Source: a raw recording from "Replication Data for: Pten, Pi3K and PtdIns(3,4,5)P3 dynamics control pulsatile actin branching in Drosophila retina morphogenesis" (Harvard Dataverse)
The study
The authors film living Drosophila retinas (pupal, inferred; exact age not recorded) by confocal microscopy, comparing wild-type eyes with eyes in which Pten, Pi3K or Rac1/Rac2 is altered, using reporters of junctions, F-actin, myosin II, Abi, PIP3 and other proteins. Pi3K makes PIP3; Pten removes it.

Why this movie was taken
It is one of several GFP::Abi recordings collected to compare wild-type, pten3 and Pi3K21B mutant eyes. This eye lacks the Pi3K regulatory subunit Pi3K21B (deletion, EGUF method). Grey is ubi-GFP::Abi, a subunit of the WAVE regulatory complex, which promotes branched actin. One panel, face-on view of ommatidia. In general, each has four cone cells inside two primary pigment cells, surrounded by lattice cells and bristles. 73 frames about 60 s apart, 0 to 72 min; 0.106 µm per pixel; no stimulus recorded. Stacks were z-aligned, smoothed and projected, so depth is lost; contrast is fixed, and brightness is not comparable between movies. Eye curvature, focus drift, bleaching or animal movement can change the visible area, overall brightness or position.

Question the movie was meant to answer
How is Abi distributed in a Pi3K21B mutant retina, and does its level at cell contacts change over about an hour?

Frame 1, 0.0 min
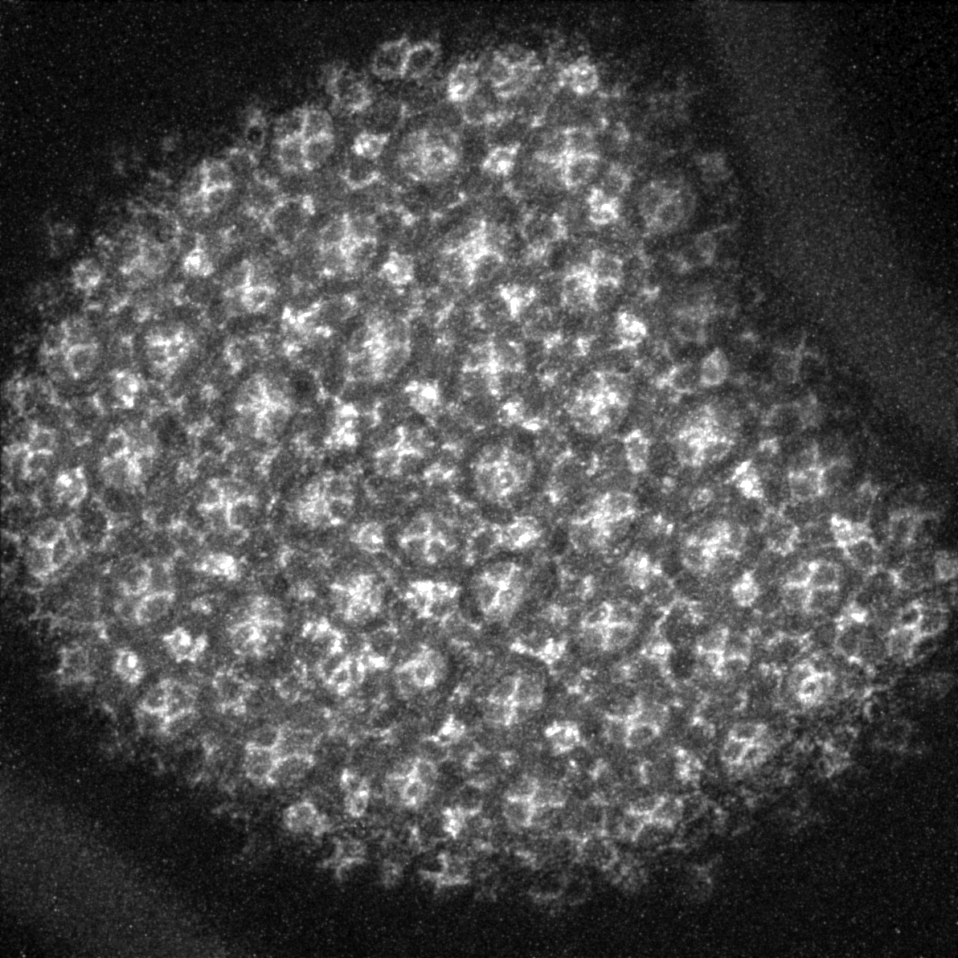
This is a living epithelium building a compound eye, in which each ommatidium's four cone cells sit within two primary pigment cells, and lattice cells and bristle groups fill the space between units. Adherens junctions hold these cells together while actomyosin contraction shortens their contacts. Abi belongs to the WAVE complex, which, when activated by Rac, drives Arp2/3 to build branched actin; in other epithelia this protrusive actin pushes membranes together and helps contacts re-expand. PIP3 can help recruit or activate WAVE, so removing Pi3K21B, which supports PIP3 production, asks whether Abi still reaches contacts and whether its level there rises and falls.

At the start, Abi is still enriched at membranes in this mutant. Cone cells concentrate it where they meet, giving many ommatidia a four-armed cross, while others hold a blurrier disc or small central ring, perhaps because the curved eye places them at different depths. Compact, intense clusters between ommatidia are probably bristle groups. Lattice cells carry patchy Abi on short contacts and vertices, and the primary pigment cells form dimmer surrounds with diffuse signal. Abi therefore does not strictly need Pi3K21B to localise, but whether its level is reduced, or pulses, cannot be judged from one frame without a wild-type comparison.

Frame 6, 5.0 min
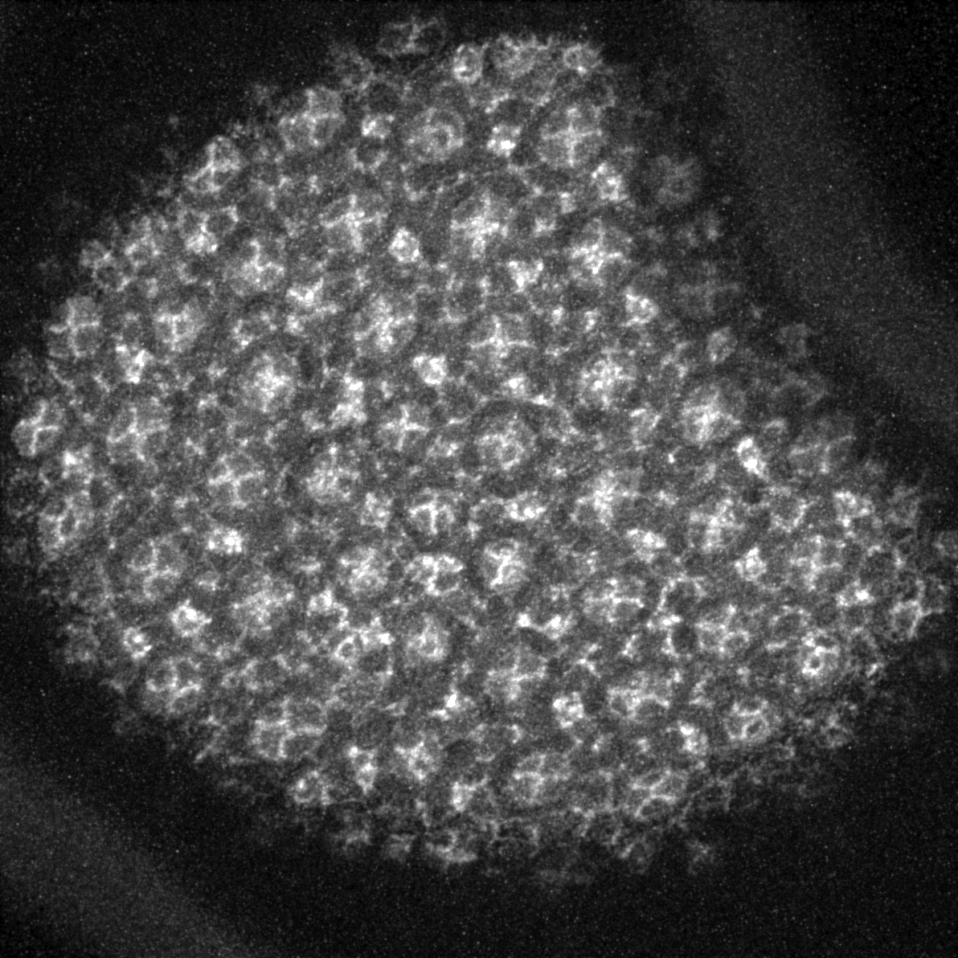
The retina keeps Abi in the same places over these five minutes, so its cells seem to be maintaining an Abi distribution rather than building a new one. The same cone-cell groups and probable bristle groups can be followed throughout, with Abi still strongest where cone cells meet and in the bristle clusters, and the eye as a whole shifts by about 2.6 µm without its cells exchanging neighbours.

Within that stable pattern, Abi on individual contacts looks uneven from minute to minute. In one central ommatidium the cone-cell cross sharpens by 2 min and is weaker at 5 min, while a neighbour's cross becomes clearer. These changes are not synchronised between ommatidia. They could reflect local WAVE complex recruitment and release, but slight focus or tilt changes in a projected stack, or noise in single frames, would look the same, so they are not yet evidence of pulses. The brightest membranes dim by about 5% and the diffuse signal by slightly less, a shared drop small enough for bleaching or depth. Abi can therefore stay at membranes without Pi3K21B, at least over this interval.

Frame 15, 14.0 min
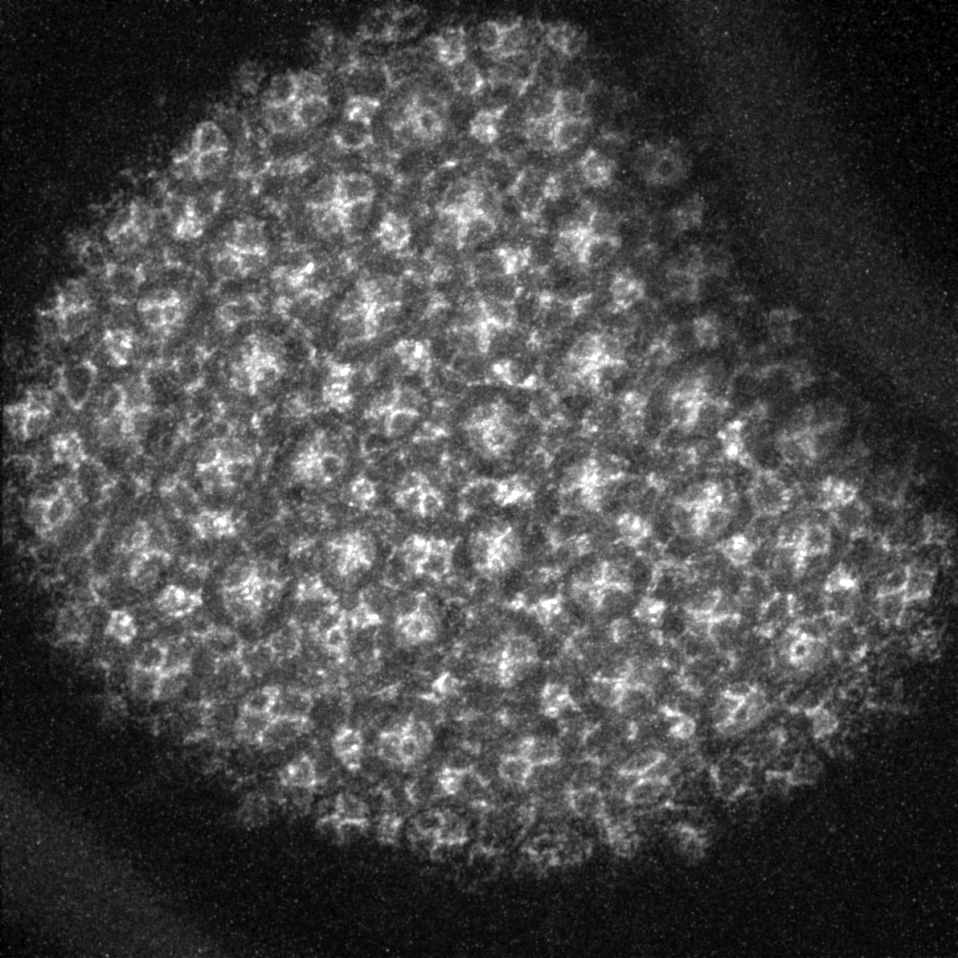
The retina is still maintaining its Abi pattern rather than remodelling it. The same cone-cell groups and probable bristle groups persist, with no visible neighbour exchange. Wild-type cone cells exchange neighbours over about 10 h (PMC8180261), so minutes of stability are expected. The eye drifts about 2 µm and slips back by 1 µm at 12 min.

One central ommatidium seems to switch in single frames, its cone-cell Abi looking like a small ring at 8 min, more like a cross at 10 min, a ring again at 11 min and a cross by 12 min. When neighbouring minutes are combined, ring and cross are both there, in the same places: arms of Abi where the cone cells meet, and a ring about 2 µm across set off-centre among them. The cone cells are therefore probably holding one arrangement, with single frames showing it incompletely because of noise or small depth shifts, rather than moving WAVE complex among membranes. The neighbour keeps its cross.

A short, Abi-rich lattice contact beside this unit stays bright throughout, so Abi can persist there without Pi3K21B.

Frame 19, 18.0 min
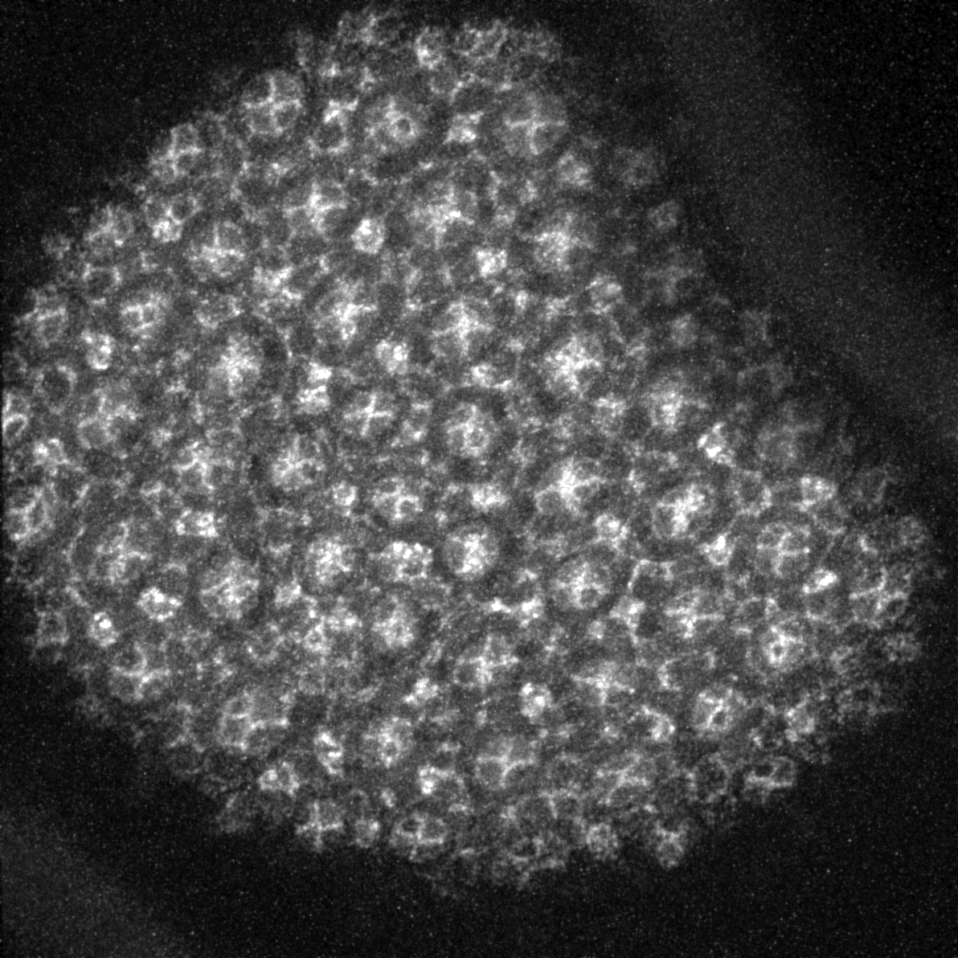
Lattice contacts keep their Abi as the retina holds its pattern, and the changes seen at single contacts are small. The short contact beside the central ommatidium stays within a few percent of its level from 14 to 17 min. It is about 14% weaker only at 18 min, the minute in which the whole eye shifts by 2 µm, so a change of depth explains this dip at least as well as WAVE release.

A lattice contact a couple of rows away goes from a beaded to a crisper Abi-rich line, clearest from 16 to 18 min. Its contrast rises by about a quarter, but only to the level it already had at 10 to 11 min, so this is fluctuation within its earlier range. Gain there and loss beside the central unit are too slight, and too close to the eye's movement, to show independent WAVE recruitment.

Cone cells keep Abi where they meet. One small group's cross blurs at 16 min and is crisp again by 18 min, and in the central unit the ring and cross still coexist when neighbouring minutes are combined. No neighbour exchange is evident. Abi remains at contacts without Pi3K21B, and turnover there is not demonstrated.

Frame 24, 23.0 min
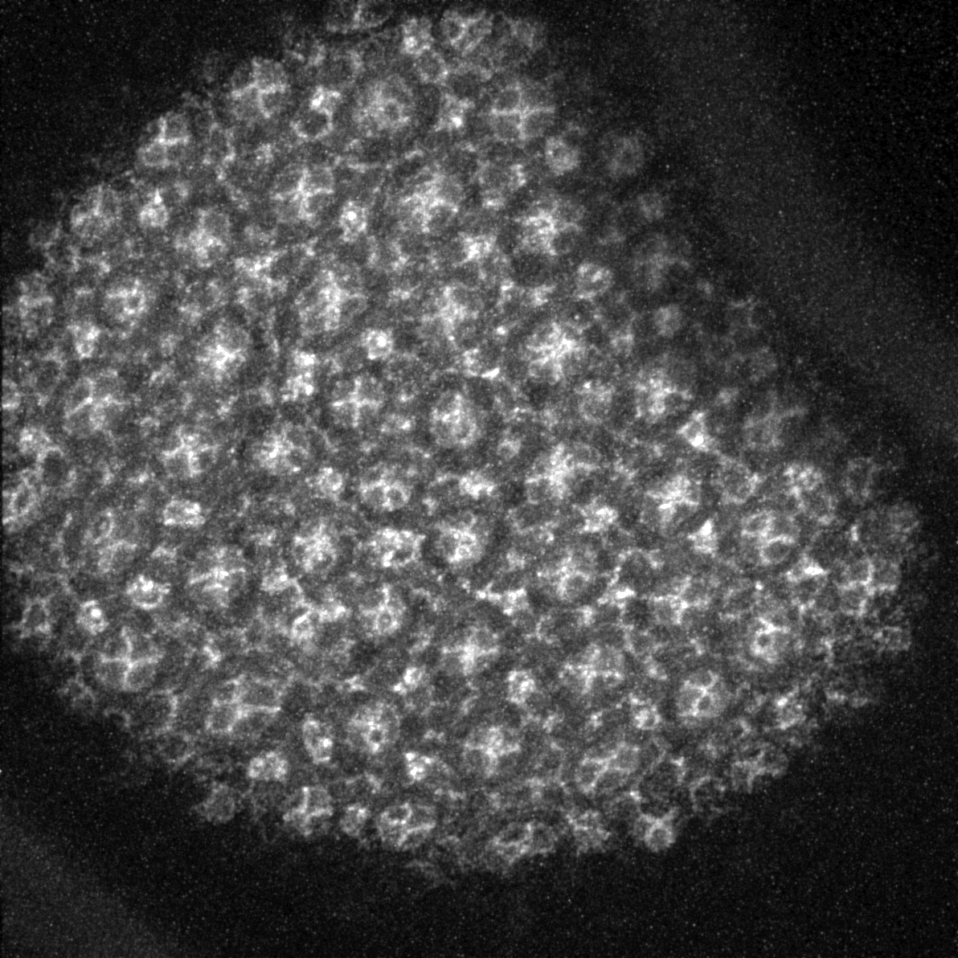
The retina keeps its arrangement, and its Abi-rich structures keep their shapes more than single frames suggest. A compact, Abi-rich cluster between ommatidia near the eye's receding edge has a triangular outline, with a thin arm reaching toward a neighbouring ommatidium that is clearest at 21 to 23 min. A similar outline and a fainter arm are already present before 20 min, so WAVE complex need not have spread outward here. The arm probably marks a lattice contact joining a bristle group or vertex, seen better when tilt or depth favours it. A nearby cluster also looks more triangular by 23 min.

Just above the central ommatidium, the short Abi-rich contact is a thin line at 19 min, somewhat less distinct at 20 to 21 min and about a tenth brighter by 22 to 23 min. It never empties, so this is a mild fluctuation rather than a loss and return. The neighbouring cone cells keep their cross throughout, so cone-cell contacts there retain Abi without Pi3K21B.

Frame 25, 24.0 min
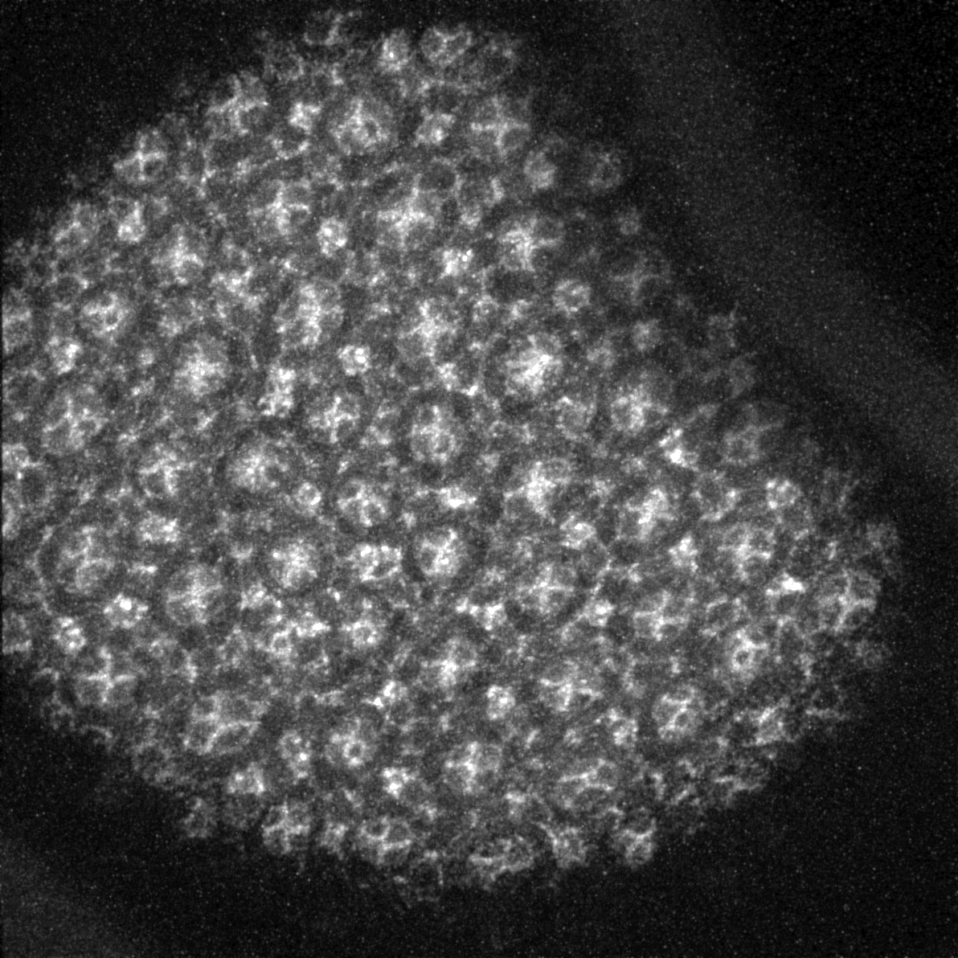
The retina keeps its cell arrangement as the eye shifts by about 3 µm in this single minute, and a few of its lattice features lose definition. The Abi-rich contact above the central ommatidium shortens slightly and dims by about 6%. Near the receding edge, the triangular cluster stays intense but its thin arm is less distinct, and the neighbouring cluster loses its clear triangular outline. The neighbouring cone-cell cross also becomes less regular.

The tissue as a whole does not blur, since contacts and diffuse signal keep the same relation as a minute earlier. The change is therefore local and mixed, as expected if a curved epithelium tilts slightly and a different depth of some cells is sampled, rather than WAVE complex leaving many contacts at once. Cone cells and probable bristle groups still concentrate Abi without Pi3K21B.

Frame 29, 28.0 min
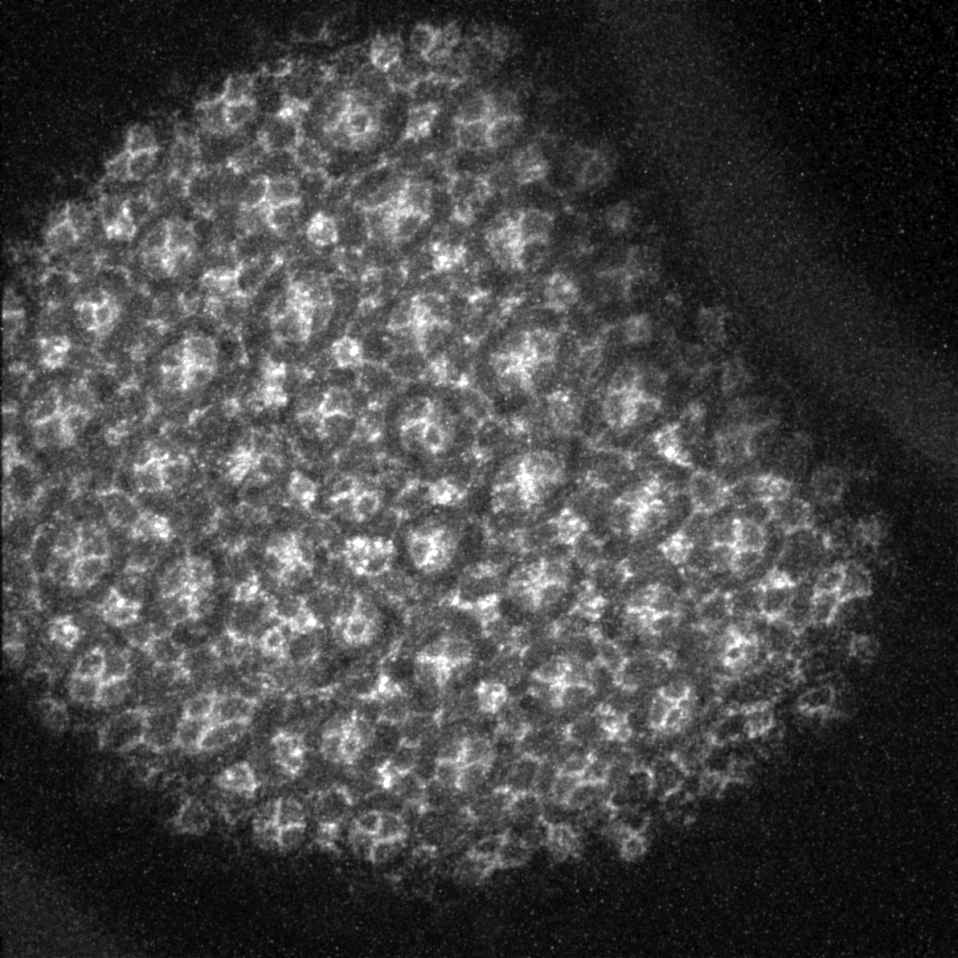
The central ommatidium's cone cells now show their ring of Abi plainly for several minutes. A small ring with radiating arms is clear by 25 to 26 min and still there at 28 min. Combined over neighbouring minutes, the same ring and arms were already present earlier, so the arrangement is being maintained and is merely seen more clearly now. The ring lies off-centre among the arms, so it could outline one cone cell's narrowed apical surface, or a particular depth within the unit. The neighbouring cone-cell group keeps a cross until 27 min, then looks more three-armed.

The Abi-rich contact above the central unit loses about a third of its contrast between 26 and 28 min, yet a spot remains. A second lattice contact about 24 µm away weakens in the same two minutes. Such a shared dip points to a common cause, probably depth, rather than WAVE release at one contact. Near the receding edge, the triangular cluster and its arm are distinct again. The retina keeps its cell arrangement and its Abi pattern without Pi3K21B, and pulsing is not shown.

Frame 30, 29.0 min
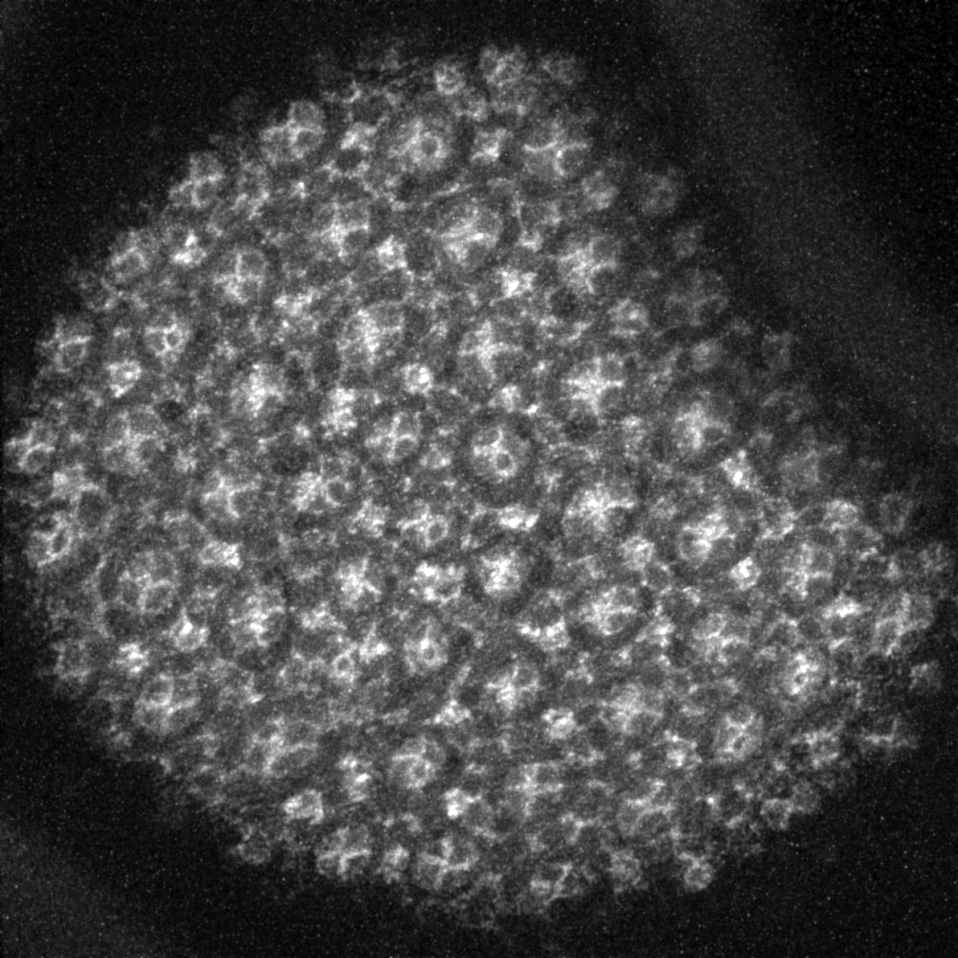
The retina moves about 8 µm as a nearly rigid sheet in this minute, more than twice the shift at 24 min, yet its cells keep their neighbours and their Abi. Cone-cell and probable bristle groups on opposite sides travel almost the same distance, so movement of the animal or eye is more likely than tissue flow. Units newly visible at one margin were simply carried into view.

The central unit keeps its off-centre Abi ring, while the neighbouring cone cells change from a three-armed pattern back to a clear four-armed cross. That quick return suggests the missing arm lay at another depth, or was briefly low in Abi, rather than being a contact that was lost. Near the receding edge, the triangular cluster becomes more compact and its arm fades again, as at 24 min, which favours tilt or depth over WAVE release. Cone-cell contacts still hold Abi without Pi3K21B, but this minute adds no secure evidence of pulsing.

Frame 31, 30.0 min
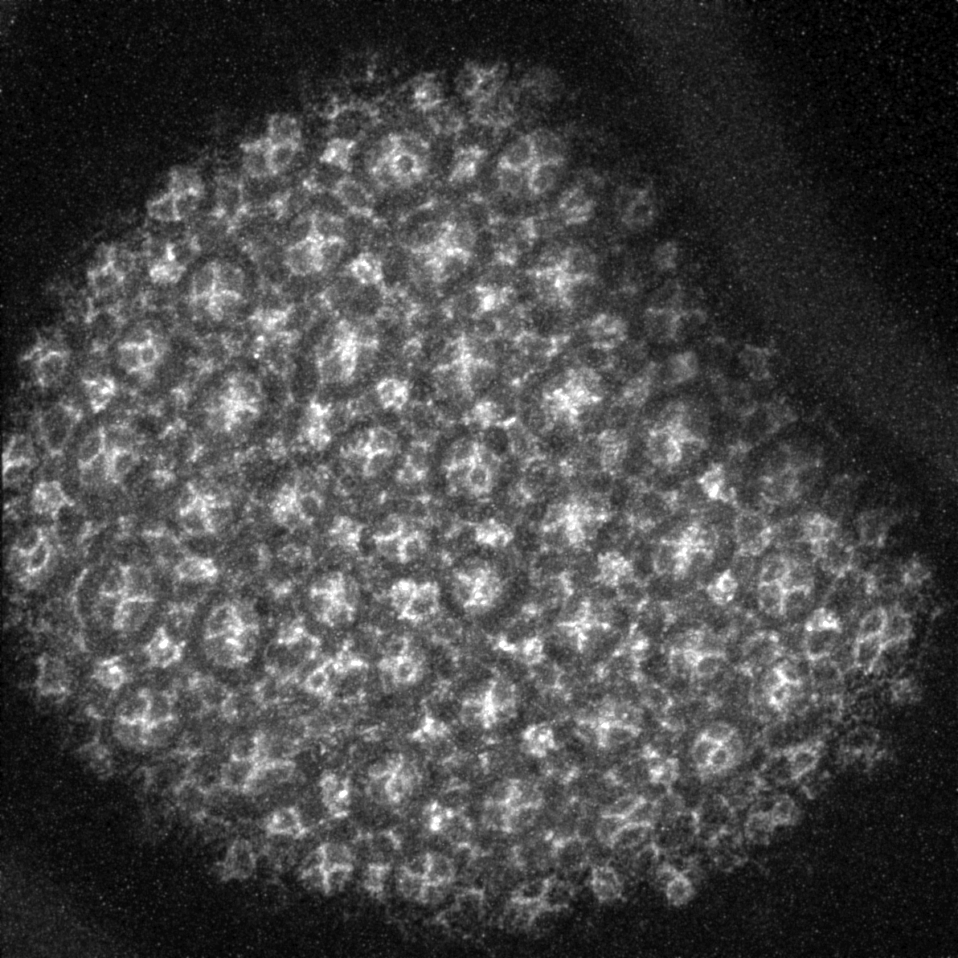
The retina shifts by about another 3 µm with its cell arrangement intact, while individual units look clearer or blurrier in different directions. Cone cells just above the central unit show a clearer four-armed cross, as does a group toward the opposite margin, and some probable bristle groups resolve into small rings of membrane Abi around a dimmer centre. Contacts across the tissue do not sharpen as a whole, so these are local differences, more likely in depth or tilt than in WAVE recruitment.

The central unit keeps its off-centre ring through two successive shifts, so that arrangement belongs to the cells rather than to one position of the eye. The Abi-rich contact above it is again a short line, having recovered from its dip at 28 min. The second lattice contact that dimmed with it has also recovered. Two contacts falling together and returning together as the eye moves argue for a shared change in depth, not for renewed recruitment at one site. Abi still reaches cone-cell, bristle and lattice contacts without Pi3K21B.

